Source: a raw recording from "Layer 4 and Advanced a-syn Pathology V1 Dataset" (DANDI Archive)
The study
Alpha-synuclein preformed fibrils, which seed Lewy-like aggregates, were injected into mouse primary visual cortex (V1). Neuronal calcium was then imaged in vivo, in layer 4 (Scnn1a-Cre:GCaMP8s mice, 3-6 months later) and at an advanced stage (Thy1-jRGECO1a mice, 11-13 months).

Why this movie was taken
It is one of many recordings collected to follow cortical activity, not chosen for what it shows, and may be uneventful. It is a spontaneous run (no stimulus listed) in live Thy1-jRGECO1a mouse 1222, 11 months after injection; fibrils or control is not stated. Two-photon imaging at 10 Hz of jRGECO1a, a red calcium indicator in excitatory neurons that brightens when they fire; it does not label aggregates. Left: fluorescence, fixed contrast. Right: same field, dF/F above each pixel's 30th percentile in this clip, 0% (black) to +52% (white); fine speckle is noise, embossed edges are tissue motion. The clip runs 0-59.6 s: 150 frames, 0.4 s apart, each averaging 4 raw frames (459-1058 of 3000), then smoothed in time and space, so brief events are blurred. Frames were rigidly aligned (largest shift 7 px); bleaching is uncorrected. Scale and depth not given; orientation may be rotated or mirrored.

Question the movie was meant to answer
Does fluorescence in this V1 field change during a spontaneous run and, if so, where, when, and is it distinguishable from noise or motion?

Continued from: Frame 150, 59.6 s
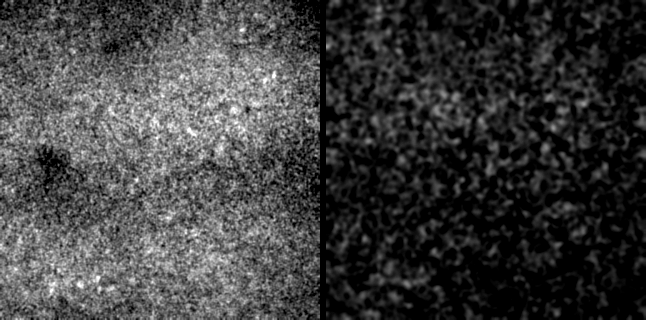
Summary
Excitatory neurons in V1 admit calcium when they spike. jRGECO1a reports this as compact transients in cell bodies or dendrites, and as diffuse neuropil brightening when many fine processes are active together. Over this minute the network alternated between patchy co-activity and sparse firing. From 0.8 to 6.0 s, changing groups of sources brightened, with field-mean dF/F peaking near 16% at 3.2 s. Neuropil dimmed at 6.4 s, and until about 36 s single sources or small groups (as at 18.0 and 22.8-23.6 s) brightened for about a second, some in the same place more than once. Neuropil rose broadly at 36.8 s, probably through returning shared input. Compact sources followed at 37.2-37.6 s, and activity then concentrated in one lower corner at 41.2-41.6 s. A trough at 42.4-43.2 s, with raw fluorescence about a tenth below quiet, was followed by brief recruitments and staggered transients until few compact sources remained at 59.6 s. Depth movement probably shaped some of this turnover.

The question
The movie answers partly. Fluorescence clearly changes: compact sources far exceed the speckle at 4.8, 29.2 and 41.6 s, brighten in the raw image too, and are absent at 0.0 and 59.6 s. Changes were densest at 0.8-6.0 and 36.8-42.0 s; the most localised neuropil rise was in the lower corner at 41.2-41.6 s. Noise is therefore an unlikely explanation for the brightest events. Motion is harder to exclude. The source beside the small dark patch brightened at 26-30 s while neighbouring standing points stayed flat, which favours calcium. The joint loss at 4.4 s is not too fast for jRGECO1a in these mice (half-decay under 200 ms, PMC6181368), but it coincided with the largest tissue displacement. Rigid alignment cannot correct depth, and blood-volume changes could add to the shared dimming (PMC12119086). Nothing here shows an effect of alpha-synuclein.

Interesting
First, tissue movement accompanied co-activity: edge streaks from alignment appear at 4.4-5.6 and near 40.0 s, not in the quiet frames, and standing bright points lose up to a quarter of their contrast in the first episode. Arousal or locomotion could drive both, or movement could mimic activity. Yet another spontaneous run from this mouse reached a field mean near 13% with a largest alignment shift of only 2 px, so large displacement is not required. Confidence in the association is low to moderate. Recording running, pupil size and an activity-independent fluorophore would separate these.

Second, part of the first episode's pattern returned in the second: the arrangement of sources at 5-7 s resembled that at 37-40 s more than almost any other distant pair of moments, and the lower corner was raised in both. A recurring ensemble or a revisited depth could explain it. Confidence is moderate for the recurrence and low for the cause. Longer volumetric imaging and correlation maps would test it.

Third, the isolated source opposite that corner, which looks like a cell body with a dark nucleus, peaked at 41.2-42.0 s, dimmed, and peaked again near 44.4 s while upper neuropil stayed low. This could be two bouts of firing, perhaps altered excitability. Confidence is low. Targeted electrophysiology with calcium imaging, compared between fibril and control mice, would test it.

